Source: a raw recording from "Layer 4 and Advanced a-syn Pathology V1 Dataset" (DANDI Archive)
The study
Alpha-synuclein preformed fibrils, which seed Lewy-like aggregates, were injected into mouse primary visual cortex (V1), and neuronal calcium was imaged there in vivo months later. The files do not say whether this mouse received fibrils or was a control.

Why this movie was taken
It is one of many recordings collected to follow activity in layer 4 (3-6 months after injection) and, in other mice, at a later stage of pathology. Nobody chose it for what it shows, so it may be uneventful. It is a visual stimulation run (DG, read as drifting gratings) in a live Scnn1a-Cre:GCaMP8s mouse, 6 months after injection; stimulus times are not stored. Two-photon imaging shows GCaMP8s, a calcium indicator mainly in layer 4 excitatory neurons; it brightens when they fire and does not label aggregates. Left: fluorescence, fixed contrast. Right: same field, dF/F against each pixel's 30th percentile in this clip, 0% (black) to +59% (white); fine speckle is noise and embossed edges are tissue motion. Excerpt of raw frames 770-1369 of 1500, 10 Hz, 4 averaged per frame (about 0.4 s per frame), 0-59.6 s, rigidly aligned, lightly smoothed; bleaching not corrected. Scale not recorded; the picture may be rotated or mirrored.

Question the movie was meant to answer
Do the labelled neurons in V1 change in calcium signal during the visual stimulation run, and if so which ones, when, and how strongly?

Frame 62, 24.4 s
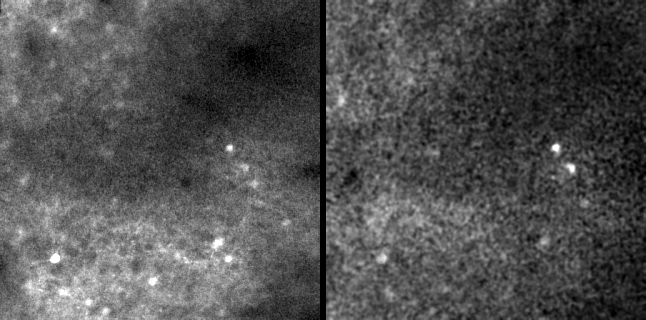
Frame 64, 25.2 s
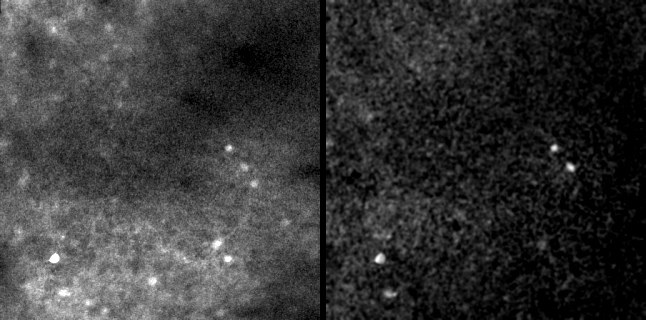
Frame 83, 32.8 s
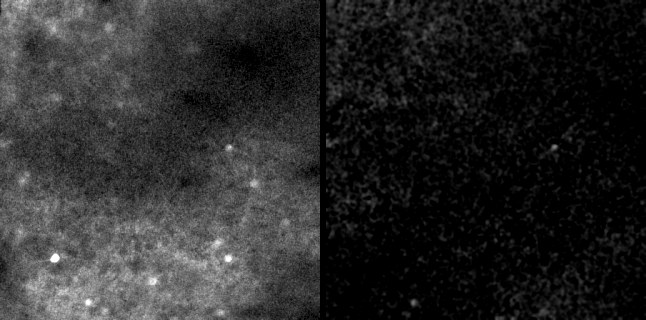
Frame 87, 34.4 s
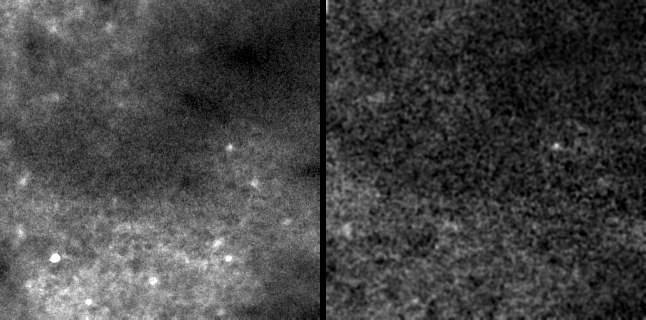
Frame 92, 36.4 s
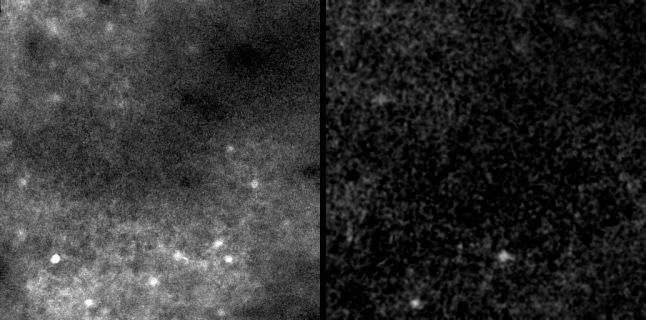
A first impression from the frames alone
Left-margin somata go dark, then flare roughly 2 s later, four times. Seen: this site is a dark patch, at or below its own baseline, at 24.4-25.2, 36.4, 40.8 and 56.0 s. One of the two somata is then raised at 26.8-27.2, 38.8, 42.4 and 58.0-58.4 s. The dark moments lie close to multiples of 4 s and the flares fall between them. Inference: a cell suppressed during one phase of a repeating stimulus and released in the next, such as an offset or rebound response, would look like this. Lateral or depth movement of two close somata, locked to the stimulus or to behaviour, could also create dark-bright alternation. A counterexample is 11.6-12.8 s, when the site is faintly raised during a neuropil peak, and the flare at 16.8 s has no obvious dark phase before it.

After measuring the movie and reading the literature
Cells flare; dark patch not shown as silencing
Two neighbouring brain cells do light up, mostly at different times, but the dimming said to come before each flare is no bigger than expected from noise and the glow around the cells once we allow that the darkest moments were hand-picked, so switching off and rebounding is neither shown nor fully excluded.

First, what cannot be tested or went against this reading. Stimulus times are not stored, so an offset or rebound response cannot be tested directly, and depth motion is judged only indirectly. Four of the six dark frames are below cell A's own 30th percentile, and at the claimed lag dark runs precede A flares in 7 of 9 or 6 of 10 cases (p = 0.01).

The brightenings are real. The site is two touching somata, and separate masks plus a two-Gaussian fit show that of the four claimed flares two are mainly A, one is B alone and one is both. So the site does not hold one cell flaring four times.

The dark phases are visible in the dF/F panel: A shows 0-7% where its ring shows 8-22%. The ring is clearly raised in only three of six frames, so contrast alone does not explain them. Raw A is 2.7% low on average (p = 0.087), or about 5% low after removing its expected share of the ring (p = 0.006-0.008). Those p values treat the frames as random, but they were picked because they looked dark. When the surrogates are picked the same way, p is 0.31-0.32, or 0.13-0.14 with larger neuropil weights. A's raw fall in its own darkest frames is also ordinary, percentile 49 of 171 sites. An added 5% fall would be detected.

One property of A is unusual: it follows its ring with slope 0.23, lowest of 171 sites, though other estimates range from 0.24 to 0.88. That would make it look dark when neuropil rises. Whether it reflects optics, a bright steady soma or active suppression is untested.

Timing is mixed. Global brightness and B carry a 4 s rhythm, A does not. The lag result weakens to p = 0.07-0.25 at other lags and 0.08 at looser thresholds, and raw A before four onsets is not reliably low (p = 0.11).

Processing matters. The 30th-percentile baseline and 0% floor create the hole's appearance. Four-frame averaging limits timing to 0.4 s, and the excerpt (600 of 1500 raw frames) holds too few flares for a firm test. None of these would create the flares, and lateral motion is too small.

In five other movies dark-against-ring frames are common (36-75% of sites), and a pre-flare dip is mixed.

No source paper was found. The nearest paper opened is FISSA, an analogue only. I infer ordinary transients in two neighbours, with dark patches from contrast, noise and selection (about 65%); suppression and rebound stays possible (about 12%).

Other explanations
1. Suppression then rebound or offset response in A. For: the lag result (p = 0.01 at the two stricter thresholds, 0.08 at the two looser; other lags 0.07-0.25), a low slow baseline before the 41.6 and 57.2 s flares, and the low ring slope, which active suppression could also produce. Against: the lag was taken from the claim and rests on few A flares; raw A before four A onsets (11.6, 26.8, 41.6, 57.2 s) is at percentile 24, 27, 58, 11 of quiet windows, mean p = 0.11; selection-matched p = 0.13-0.32; no 4 s locking in A. About 12%.
2. Slow low state of A of unknown cause, 33-41 and 53-57 s, with no A flare after the first part at 33-36 s. About 15%.
3. Lateral or depth motion. Predicted change is too small and flares survive a free-position fit. Depth was judged only from structure gain, which falls to about 0.77 near 44.4-46.5 s and may shorten the long A flare. About 5%.

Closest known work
Nearest: PMC5823956 (FISSA), opened as passages, a check. It states that subtracting neuropil can give negative signals when neuropil exceeds the soma signal. Same: an apparent drop tied to neuropil. Differs: the panel here is unsubtracted dF/F, so this is an analogue, not the same mechanism. Left as new: nothing established.
PMC4537103, opened as passages, a check: late V1 reactivation after a grating flash, starting hundreds of ms later and lasting about 2 s. Differs: it follows an early activation, not a dark phase; L2/3, Fura 2, known stimulus times.
PMC8643497, opened as passages, a check: cortical calcium imaging with alpha-synuclein seeding, traces neuropil-corrected. Differs: striatal injection; the passages read do not describe this pattern.

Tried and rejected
Motion as cause of the flares: rejected. 4 s locking of A: not found, though the same test finds it in global brightness and B. Dip before flares as a dataset-wide rule: lower in 4 of 5 other movies but beyond 2 sem in only two, reversed in one; the unpaired version was negative in all five (-0.08 to -0.46 sd) and slightly positive in the main movie (+0.11, n 3 flares), and a check added a paired earlier window because event selection could bias it. A pure neuropil-rise account, which the first draft favoured more strongly: narrowed, as it covers 3 of 6 frames. Neuropil-subtracted A: pooled z -1.1, -2.0, -2.8, -3.5 for weights 0, 0.4, 0.7, 1.0; the largest weights exceed A's quiet-frame slope of 0.24-0.47 but not the all-frame detrended 0.88. Lag test: run for A, B and pooled, four thresholds and three lags; B shows nothing (p 0.27-0.77). Scripts: a check failed, the last part of a check failed and was redone in a check, and the cross-site dip comparison in a check returned NaN and was redone in a check.

